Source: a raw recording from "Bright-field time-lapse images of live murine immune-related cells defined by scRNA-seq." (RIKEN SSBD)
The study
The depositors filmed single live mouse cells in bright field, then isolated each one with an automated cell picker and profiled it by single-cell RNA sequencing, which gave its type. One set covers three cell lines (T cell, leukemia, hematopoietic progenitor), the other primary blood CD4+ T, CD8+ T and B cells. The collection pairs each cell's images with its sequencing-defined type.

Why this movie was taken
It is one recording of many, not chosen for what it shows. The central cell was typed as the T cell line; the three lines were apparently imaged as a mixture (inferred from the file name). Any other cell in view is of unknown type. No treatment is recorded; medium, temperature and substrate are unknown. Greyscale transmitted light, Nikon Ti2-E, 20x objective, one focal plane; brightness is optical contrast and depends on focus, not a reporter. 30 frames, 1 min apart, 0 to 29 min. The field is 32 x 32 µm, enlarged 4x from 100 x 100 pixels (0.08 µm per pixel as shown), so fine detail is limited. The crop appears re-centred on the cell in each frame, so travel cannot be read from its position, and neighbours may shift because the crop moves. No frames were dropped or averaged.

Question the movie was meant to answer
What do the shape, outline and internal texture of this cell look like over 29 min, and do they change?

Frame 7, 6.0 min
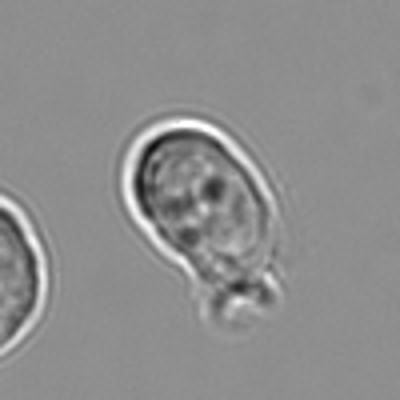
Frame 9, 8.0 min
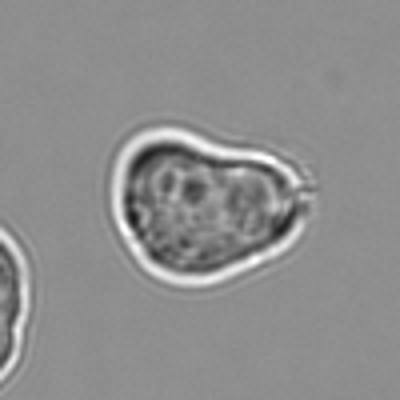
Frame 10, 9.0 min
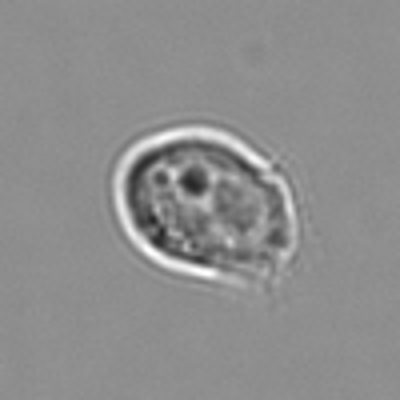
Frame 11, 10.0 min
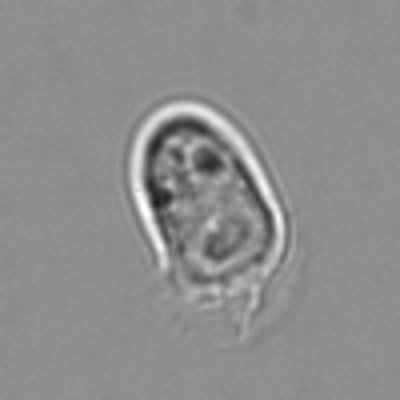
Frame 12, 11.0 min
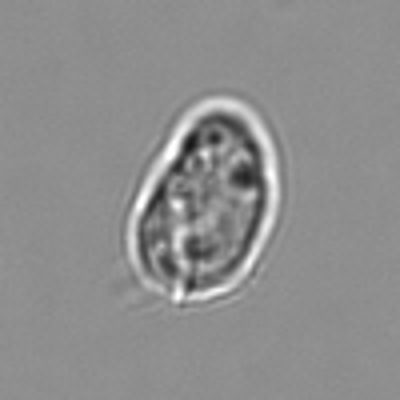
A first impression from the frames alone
The rear acts like a compass: heading survives repeated front collapse and a six-minute pause. From 6 min on, the blunt rear mostly faces the same side of the field, while the front sweeps about a common heading. The largest excursion is at about 12 min. During the 22-28 min pause the front swings to one side (23-25 min), to the other (26-27 min), then back. At 29 min the cell moves off in roughly the direction of the earlier run. This suggests that directional memory lies in a stable rear, not in any single protrusion (inference). A shallow gradient, substrate anisotropy or flow could impose the same heading.

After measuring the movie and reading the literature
Front and rear turn together around one heading
In one of six movies, a crawling mouse T-line cell paused once for about six minutes and then set off again close to its earlier direction, but its rear swung nearly as much as its front, so the movie does not show that the rear stores the direction.

The tests that would decide this claim, neighbour headings in the uncropped field, more pauses, and a perturbation of the rear, cannot be run on this record. The one that can, rear against front bearing, did not separate them.

The count is one pause and one restart, in one cell of six movies. Travel is measurable: the crop's faint background is camera-locked, and cross-correlating it recovers a consistent path. The cell ran 63 um at 44 deg between 15 and 22 min, nearly stopped until 28 min (3.8 um net), and moved 8.6 um at 29 deg in the last minute. So a pause with a roughly kept heading is seen, at about 8% isotropic chance.

The rear-specific claim is not supported. Over 24 frames with hand-placed landmarks the rear's circular SD is 29 deg and the front's 35; the interval on the difference includes zero. Deviations correlate at 0.85 with slope one, and the rear turned to 102 deg with the front at 11-12 min. Against this reading, the rear's autocorrelation is slightly higher, its SD in the pause is lower (21 v 32 deg), and a granule near the rear is steadier still. These are small, and a blunt end gives a steadier bearing than a thin tip. Front swings seem to come a minute before rear swings, but an automated version shows almost no lag.

Both ends spread less than a free rotational walk (p about 0.02-0.03), although a direct test for return to the mean did not clear its null. In frames 1-6, omitted by the finding, the tip swung widely. What holds the heading is untested. Ordinary whole-cell polarity would do it; so would an outside bias. The one neighbour that could be followed moved a similar net distance in a similar direction, though its individual steps differed. In another movie a round progenitor-line cell went 147 um at 63 deg, and the six net headings cluster about 52 deg, on different plates and with some tiny displacements. Halting and shape change suggest crawling, but the heading may have been imposed.

No other opened movie has a comparably polarised cell, so nothing is claimed beyond this cell. No projection or averaging was used; the crop hides the field, and camera-frame motion still contains any dish or stage drift.

The nearest paper opened, PMC7877599, already describes polarity memory held by rear myosin in amoeboid cells; PMC8595366 and PMC2808253 link rear strength or uropod stability to persistence. What is left as new is one six-minute pause in one cell. The record has no motility analysis, and no associated paper was found.

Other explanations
(1) External bias (flow, tilt, gradient, plate or stage drift), alone or added to polarity: 0.35. For: the left neighbour's fitted centre moved 14.3 um right and 16.1 um down over frames 1-15, against 15.4 and 10.1 for this cell, 1 of 1 neighbour that could be followed, seen in 8 frames, identity across the gaps assumed, centre from a partial arc. A round progenitor-line cell with no visible polarity went 147 um at 63 deg. Net headings of 6 cells cluster at 52 deg, R = 0.79, Rayleigh p = 0.018. Against: neighbour and cell steps differ minute by minute (frames 13-14: 6.2,-5.0 v 1.5,-0.2 um); this cell halted for six minutes; 1 of 6 cells went to 137 deg; plates differ and some displacements are tiny.
(2) Rear as an independent compass: 0.1. For: the small differences listed under observation, none decisive (SD interval includes zero). Against: the rear co-rotates with slope one; lag order, if real, is front first. A broad blunt end gives a steadier bearing than a thin tip by geometry, and landmark error was not measured separately for each end.
(3) Chance return in a persistent random walk: n = 1 pause, about 8% if directions were isotropic, higher if persistent. 0.05.
(4) Registration artefact: unlikely.

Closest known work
Nearest: PMC7877599 (opened, passages). A polarity-axis memory of about 2 min in Dictyostelium and other amoeboid cells, through myosin filaments in the rear that suppress pseudopods there while pseudopods vary within the front. Essentially the first reader's idea, with many cells and mutants. Left as new here: at most one T-line cell keeping its axis across one pause of about 6 min; no mechanism.
PMC8595366 (opened, passages): HL60 cells in channels; a strong myosin-II rear refuses new inputs and some cells revert to their original direction after transient stimulation. It cites Prentice-Mott 2016 PNAS (not opened; not found) for directional memory across removal and return of chemoattractant, linked to moesin. Differs: stimulated, confined cells.
PMC2808253 (opened, passages): in CCRF-CEM T cells nocodazole removes the stable uropod 'which could dictate the axis of migration' and raises turning; ROCK inhibition restores both. Differs: no pause or rear/front bearing comparison in the passages read.
PMC2276041 (opened, passages): T cells in 3-D collagen alternate persistent runs with localised scanning.
PMC7237209 (abstract only): T-cell speed and directional persistence are coupled.

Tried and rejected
Automatic rear from halo brightness and front from mean extension gave visibly wrong directions in many frames. Farthest-tip bearing failed in frames 14, 17, 26. Hand landmarks were used instead, placed once and not blind, with 12 px jitter in the bootstrap. The first registration gave empty peaks for some pairs (numerical fault at tiny overlaps), fixed in a check. Specks were recovered in only 3 and 1 frames, too few to prove registration independently. Rear, front and previous velocity predict the next step equally (median error 16, 15, 15 deg); a constant 45 deg does slightly better (12.5; n = 14 steps), though 45 deg was chosen from the same track.
Raw-data handling: no projection or averaging was applied. The re-centred crop does not alter bearings, but excerpting hides the rest of the field, so a shared bias cannot be excluded. One-minute sampling can miss brief reversals, and starting at frame 7 omits the unstable frames 1-6.

